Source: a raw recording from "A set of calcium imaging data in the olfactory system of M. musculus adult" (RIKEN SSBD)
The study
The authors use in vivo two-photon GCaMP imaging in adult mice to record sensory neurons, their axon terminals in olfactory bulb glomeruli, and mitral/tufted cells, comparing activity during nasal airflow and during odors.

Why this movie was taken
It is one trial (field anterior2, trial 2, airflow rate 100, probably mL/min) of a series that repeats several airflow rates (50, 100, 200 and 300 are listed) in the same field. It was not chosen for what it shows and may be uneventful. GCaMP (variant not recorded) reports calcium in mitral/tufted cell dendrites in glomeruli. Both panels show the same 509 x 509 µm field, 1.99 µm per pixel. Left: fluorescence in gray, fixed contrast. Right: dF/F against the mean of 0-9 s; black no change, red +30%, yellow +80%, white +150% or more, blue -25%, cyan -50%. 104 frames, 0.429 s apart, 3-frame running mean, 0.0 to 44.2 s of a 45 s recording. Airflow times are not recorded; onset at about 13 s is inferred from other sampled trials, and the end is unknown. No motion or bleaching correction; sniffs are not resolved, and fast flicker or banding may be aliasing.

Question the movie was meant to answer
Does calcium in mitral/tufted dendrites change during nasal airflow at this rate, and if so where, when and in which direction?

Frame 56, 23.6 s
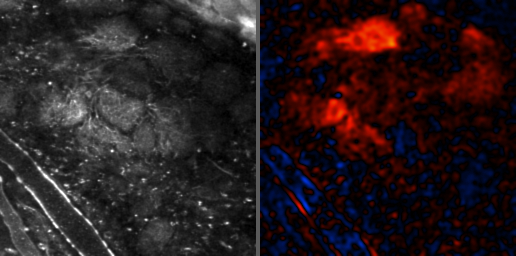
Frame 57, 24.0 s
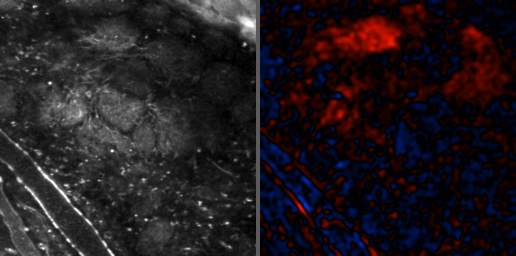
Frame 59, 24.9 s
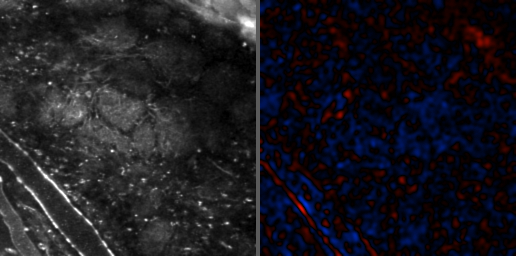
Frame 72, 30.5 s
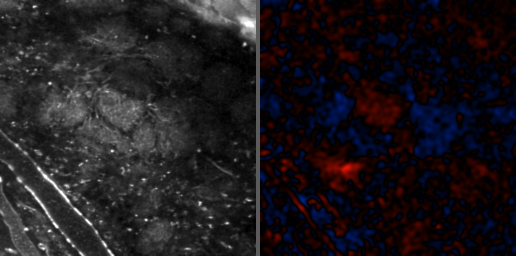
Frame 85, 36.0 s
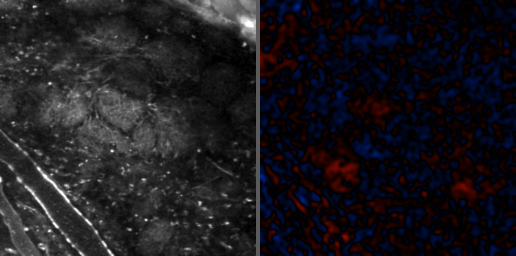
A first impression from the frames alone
A weak airflow responder becomes the active glomerulus after airflow probably ends, flanked by glomeruli that dip. The large central glomerulus rose late and less than its neighbours during the surge. After the collapse it gains calcium in separate bouts, near 27.5, 30.0-30.5, 33.0-33.9 and 35.2 s, filling its outline at about 7-8%. At 30.0-30.5 s former strong responders on both sides are about 5-7% below baseline, so the ranking of glomeruli is inverted. This could be release from inhibition after the shared drive ends, or ordinary breathing-driven input seen against fatigued neighbours. Its bouts look larger and more frequent than before airflow, but the pre-airflow sample is short.

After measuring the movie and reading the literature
Some glomeruli light up after airflow response ends
In all six recordings examined from one mouse brain field, the same few input stations of the smell system are slightly active for about ten seconds after most of the response to nasal air has ended, while the strongest responders sit just below their resting level; what causes this is untested.

What cannot be tested comes first: there is no breathing trace, blank trial or change in airflow duration, so the cause of this late activity stays open.

When air flows through the nose, most glomeruli in this field surge at about 13 s. At rates 100 and 300 they keep a weaker response and drop together near 24 s, probably when airflow stops. The first reader noticed that the large central glomerulus then brightens while stronger neighbours dip.

That is real. The central glomerulus averages +5.7% over 26-35 s and peaks at 11%, against split-half noise of 0.4%, and the signal stops near its border. Its neighbours sit 3-4% below baseline.

It repeats in 5 of 5 other movies: +6.6, +3.4, +3.1, +3.6 and +30.9%. One (100_4) is weak, and at rate 300 the glomerulus stays active rather than re-rising. To avoid picking sites by eye, I outlined late sites on the main movie alone and read them elsewhere. Four of five sites beat shifted outlines; the central one only just (0.045) and the fifth failed. Late maps resemble the main one (r 0.53-0.75); early maps do not.

The clearest late responders are two lower patches. The right patch is below baseline late in airflow and then rises in 6 of 6 movies; the left is flat or suppressed in 5 of 6, being active at rate 300. Both cross +3% at 26.6-28.7 s.

Three parts of the first reading need correction. The central glomerulus is one of four late sites and not the brightest. Its bouts are not clearly more frequent than before airflow (16 against 12); the level is raised. The dips are widespread and deeper where the surge was larger (Spearman -0.23 to -0.43), as undershoot, bleaching or adaptation would give, and fast fluctuations in the centre and flanks correlate positively. None of this supports local release from inhibition.

Averaging over three frames, light blur and the choice of baseline cannot make a ten-second, glomerulus-shaped rise. Lateral shift is at most 0.3 px where read, and punctum sharpness changes by under 3%. The vessel recovers over the same seconds, but does not follow the hump's fall.

The best explanation is stimulus-locked late activity in a fixed subset of mitral/tufted glomeruli, in this one field. Off responses (28 of 500 measurements) are known for odors in such glomeruli (PMC8474650), and sniffing can mimic them (PMC3610170). What is left as new is airflow as the stimulus and the reproducible sites. Varying airflow duration, as done for OFF juxtaglomerular cells (PMC3578271), would decide. The source paper could not be read.

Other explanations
1. Post-stimulus change in breathing driving a low-threshold subset (about 30%, overlaps the best explanation). For: offset sniff bursts occur in awake mice (PMC3610170). Against: the late sites start at different times. Breathing and anaesthesia not recorded; untestable here.
2. Residual odor or contaminant clearing slowly (about 15%). For: tails in upper right and at rate 300. Against: lower patches rise from about baseline or below.
3. Ordinary spontaneous bouts (under 5%). For: similar-sized ripples before airflow, and counts not clearly different (12 against 16). Against: same sites, same window, 6 of 6; the 0-8.6 s map does not resemble the late map.
4. Hemodynamic artefact (about 7%). For: the vessel region darkens during airflow and recovers slowly, and in 300_2 it overshoots to about +9% while late signals are present. Against: it stays there while the late hump decays, and the hump respects glomerular borders.
5. Focus or lateral drift (about 3%). Shift at most 0.3 px where read; punctum sharpness -2.9% to +1.9% across six movies. Focus at the glomeruli themselves was not measured separately.
6. Dips as bleaching, undershoot or adaptation (likely in part). Right flank still -0.3 to -4.9% at 37-44 s. Cannot make the positive hump.

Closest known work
Nearest, opened: PMC8474650. Two-photon mitral/tufted glomerular output: most glomeruli returned to baseline after odor, 28 of 500 measurements showed both on and off responses, in contrast to input. Same: a minority of M/T glomeruli with post-stimulus responses. Left as new: the stimulus is nominally odor-free airflow, and the same sites recur across repeats and rates in one field.
PMC3578271 (opened): juxtaglomerular OFF responses whose latency follows stimulus duration, proving offset locking. Differs: interneurons, odor; that test is missing here.
PMC8059884 (opened): glutamate onto M/T dendrites shows glomerulus-specific prolonged increases after odor offset. Differs: odor, glutamate.
PMC3610170 (opened): M/T glomeruli in awake mice; apparent offset responses follow sniff bursts. Supports the breathing rival.
PMC3027679 (opened): rat; airflow gives a population of M/T cells a respiration-related pattern. No late glomerular signal in the passages read.
PMC6397952 (opened): M/T cells signalling concentration decrements. Differs: odor, single-sniff time scale.
PMC12506969 (abstract only): airflow discrimination in mice; no M/T off response in the abstract.

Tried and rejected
- Local surround inhibition around the central glomerulus: dips are widespread and follow surge size; fluctuations correlate positively.
- More frequent bouts: 16 against 12, and post exceeds pre in only three of six movies. A high-pass SD comparison was dropped because the filter leaks the surge into the pre-airflow window.
- A fifth main-movie site (x50 y27) failed the shifted-mask test.
- Circular ROI choice: the lower-patch ROIs of checks were refined after seeing all movies, so a check repeated the test with main-movie masks.
- Drift, focus, duplicate frames, saturation: no duplicated frames in the main movie, two in 100_3; about 0.09% saturated pixels.
- Processing: the 3-frame running mean smears only about 0.4 s and light blur acts over a few micrometres, so neither can make a ten-second glomerular hump. Undeducted detector offset shrinks dF/F. A 0-9 s baseline includes a bright first second or two and deepens the dips, so 3-12 s was used. The airflow excerpt is the whole trial, not a chosen clip.
- Scaling with rate: one movie each at 50 and 300, only suggested; the left patch is largest at 50, against a general rise with rate.
- Onset versus offset locking: not separable.

